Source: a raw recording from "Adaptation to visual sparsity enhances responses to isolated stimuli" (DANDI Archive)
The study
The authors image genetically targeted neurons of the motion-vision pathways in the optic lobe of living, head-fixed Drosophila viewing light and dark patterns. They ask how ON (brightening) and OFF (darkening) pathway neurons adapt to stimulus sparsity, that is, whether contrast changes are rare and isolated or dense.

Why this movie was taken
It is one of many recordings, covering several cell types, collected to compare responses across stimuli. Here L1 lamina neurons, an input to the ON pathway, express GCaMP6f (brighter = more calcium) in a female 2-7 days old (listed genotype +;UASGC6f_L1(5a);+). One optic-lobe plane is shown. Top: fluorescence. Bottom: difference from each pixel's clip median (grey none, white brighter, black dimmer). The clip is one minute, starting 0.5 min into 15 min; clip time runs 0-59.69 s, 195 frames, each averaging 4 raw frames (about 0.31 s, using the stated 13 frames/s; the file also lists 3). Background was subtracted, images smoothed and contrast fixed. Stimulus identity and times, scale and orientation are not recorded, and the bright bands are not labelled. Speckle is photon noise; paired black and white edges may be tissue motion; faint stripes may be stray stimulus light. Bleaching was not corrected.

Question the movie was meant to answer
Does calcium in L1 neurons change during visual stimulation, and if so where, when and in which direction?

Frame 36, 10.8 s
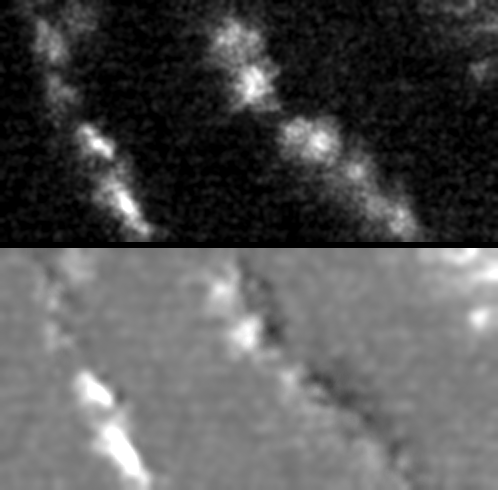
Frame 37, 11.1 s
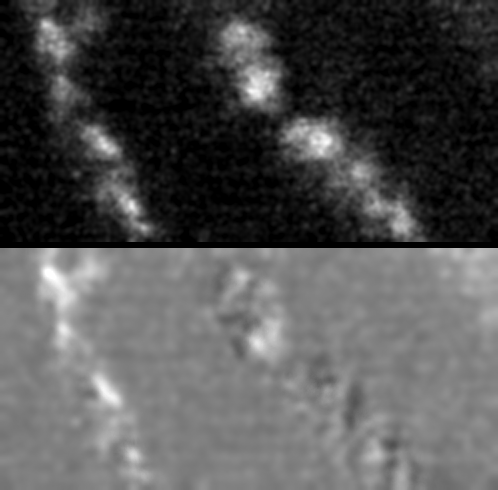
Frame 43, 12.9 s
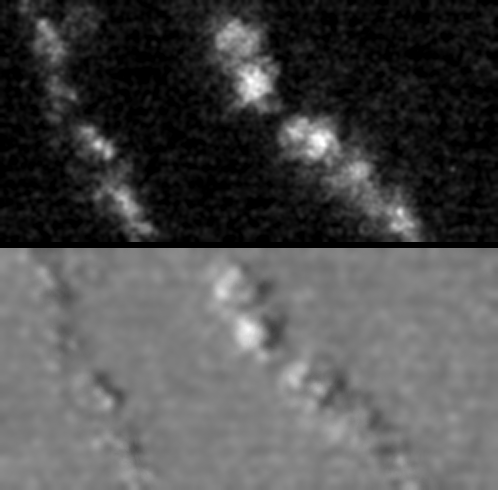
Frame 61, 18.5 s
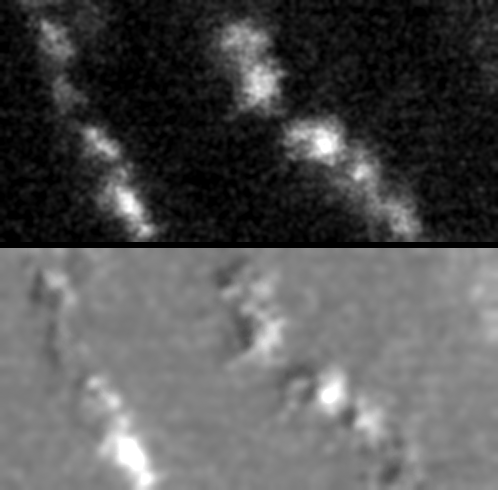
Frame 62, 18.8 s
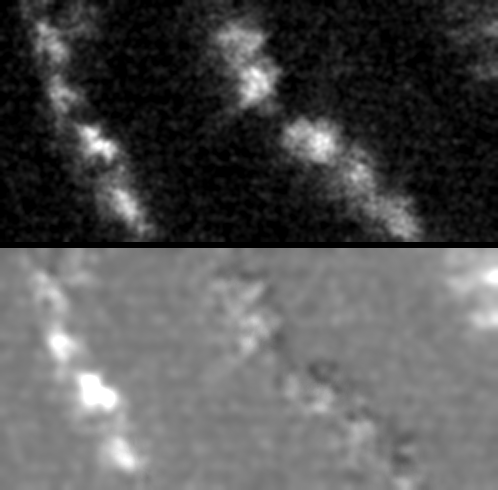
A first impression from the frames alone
The first two surges appear to recur almost exactly 129 frames later, as one block of a hidden repeating schedule. Seen: the surges at frames 36-37 and 61-63 have counterparts at frames 165-166 and 190-192. Both pairs are about 129 frames (about 39.7 s) apart, run in the same direction and start with the stronger tier. In both pairs the later member is slightly more advanced. Frame 165 already has all four swellings up where frame 36 had two. Frame 190 has the second swelling above 80% where frame 61 had about 35%. Frame 191 has lost the first swelling where frame 62 kept about 40%. The same small phase offset twice suggests a true period slightly under 129 frames. The smaller second rises also roughly match (frames 39-40 with 167-168, and 64-66 with 193-194). Inference: the stimulus sequence probably repeats. That would make spontaneous tilt unlikely, although stimulus-locked movement would remain possible. The notes list the surges but not this periodicity. The peaks are not clearly smaller on the repeat.

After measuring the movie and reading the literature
Repeated surges follow a repeating stimulus sequence
In one fly, two sweeps of activity across L1 nerve endings return in the same order about 129 frames (40 s) later, and three other flies show sweeps at matching times since recording start, so the surges follow a stimulus sequence that is shown again early in the recording.

L1 neurons carry light and dark signals into the medulla in a retinotopic array, so a pattern crossing the visual field should light up neighbouring terminals in turn. Six sweeps occur in this minute. The first reader saw that two return 129 frames later.

The limits come first. The stimulus is unrecorded, the forward predictions fall outside the clip, and a full repeat can be tested in one fly only, on two pairs. Alone that is modest evidence: random sweep times match at some long lag about 4% of the time.

Both pairs do recur. Of all lags from 10 to 159, 129 fits best (r=0.70), and sub-frame estimates are 128.3-128.9. Forward sweeps recur as forward sweeps; the two between them run in reverse. Measured shift does not explain the surges and no frames are copied. Frame averaging could not create the lag.

The stronger test is in other flies. Placed on a common clock, all three first-minute movies (one L1, one Tm1, one Tm2) show sweeps within about four frames of 36, 62 and 89. All three also show the sweep that a 129-frame period predicts at -5. The predicted plateau end appears within a frame in the other L1 fly. Against the corner trace, every fly's best phase lies within two frames of prediction.

Some measurements went the other way. With the tier as template, Tm2 fits a wrong phase equally well. The other L1 fly matches weakly (r about 0.4) and its sweep directions are unclear. Still earlier repeats, near frames 1, 27 and 54 of the first-minute movies, are absent in three of three: those movies open with another stimulus, which in the L1 fly is full-field flashing. Two of two mid-recording movies show no block. The schedule is therefore a block shown after an opening flash train and started again at least once, not a rhythm of the whole recording.

Stimulus-locked recurrence is shown by timing. That the sweeps are dark bars or edges, and the plateau a dark screen, is inference from L1's known calcium rise to darkening (PMC8967382). Summed responses are lower on the repeat but peaks are not, so adaptation is not established.

The source paper's text was not available. The finding is real and helps recover stimulus times, but it reflects experimental design and a known L1 response, so interest is low.

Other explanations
1. Spontaneous activity or tilt: under 0.01; cannot match timing in 3 of 3 other flies and 3 cell types.
2. Stimulus-locked tissue movement making the signal: about 0.03; left-field flux rises 18-66% at sweep frames and the surge trace does not follow measured shift (r=-0.02). Against this dismissal: shifts of up to 3.5 display px do occur at sweep frames, and out-of-plane movement is not measured.
3. Shared but shuffled schedule whose trials happen to coincide: about 0.05; it would have to give matching times for 165 and 190, the sweep at -5 and the plateau end at once.
4. Repetition through the whole recording: not supported. Going backward it fails in 3 of 3: the sweeps it predicts near frames 1, 27 and 54 of the first-minute movies are not seen; full-field flashing fills frames 15-58 in the L1 fly (period about 6.5 frames). So the first block begins after about frame 58. Going forward, 2 of 2 mid-recording movies show no match (best phase r=0.28 and 0.25), though they are other flies and the same test gave only 0.40 on the matching L1 fly.
5. Stray stimulus light: unlikely as main cause, since swellings light in turn and background is subtracted.

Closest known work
Nearest: PMC8967382 (opened at passages), L1 axon terminals with GCaMP6f by two-photon. Same: calcium rises transiently, then stays raised, on darkening; falls for ON edges. Differs: no repeated four-sweep block in the passages read.
PMC7485980 (opened at passages): L2 terminals give calcium rises to dark flashes shown every 5 s. Differs: L2, full-field flashes.
PMC8371135 (opened at passages): Tm9 receptive fields mapped with ON and OFF bars. Differs: cell type and stimulus.
What is left as new: only the recovered timing of this dataset's stimulus block, which the archive file does not record.

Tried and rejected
- Processing: 4-frame averaging blurs timing to about 0.3 s but cannot create a 129-frame lag or differing sweep directions. The one-minute excerpt limits the test to two pairs. Median subtraction and fixed contrast do not matter, as the top panel was used. Clip-mean filling of borders is brief. Copied frames excluded: frames 36 and 165 differ by 43.7 units, neighbours by 40.1. Single-plane imaging leaves out-of-plane movement open. Seconds depend on the 13 frames/s rate; frame counts do not.
- Lateral shift as the source: rejected.
- Coincidence: weakly excluded in this clip (about 4%), strongly by other flies.
- Identifying each sweep by waveform correlation: failed.
- Whole-trace alignment with the other L1 fly's tier: weak (best r=0.37 at offset 90, expected 93.75).
- Adaptation: not established.

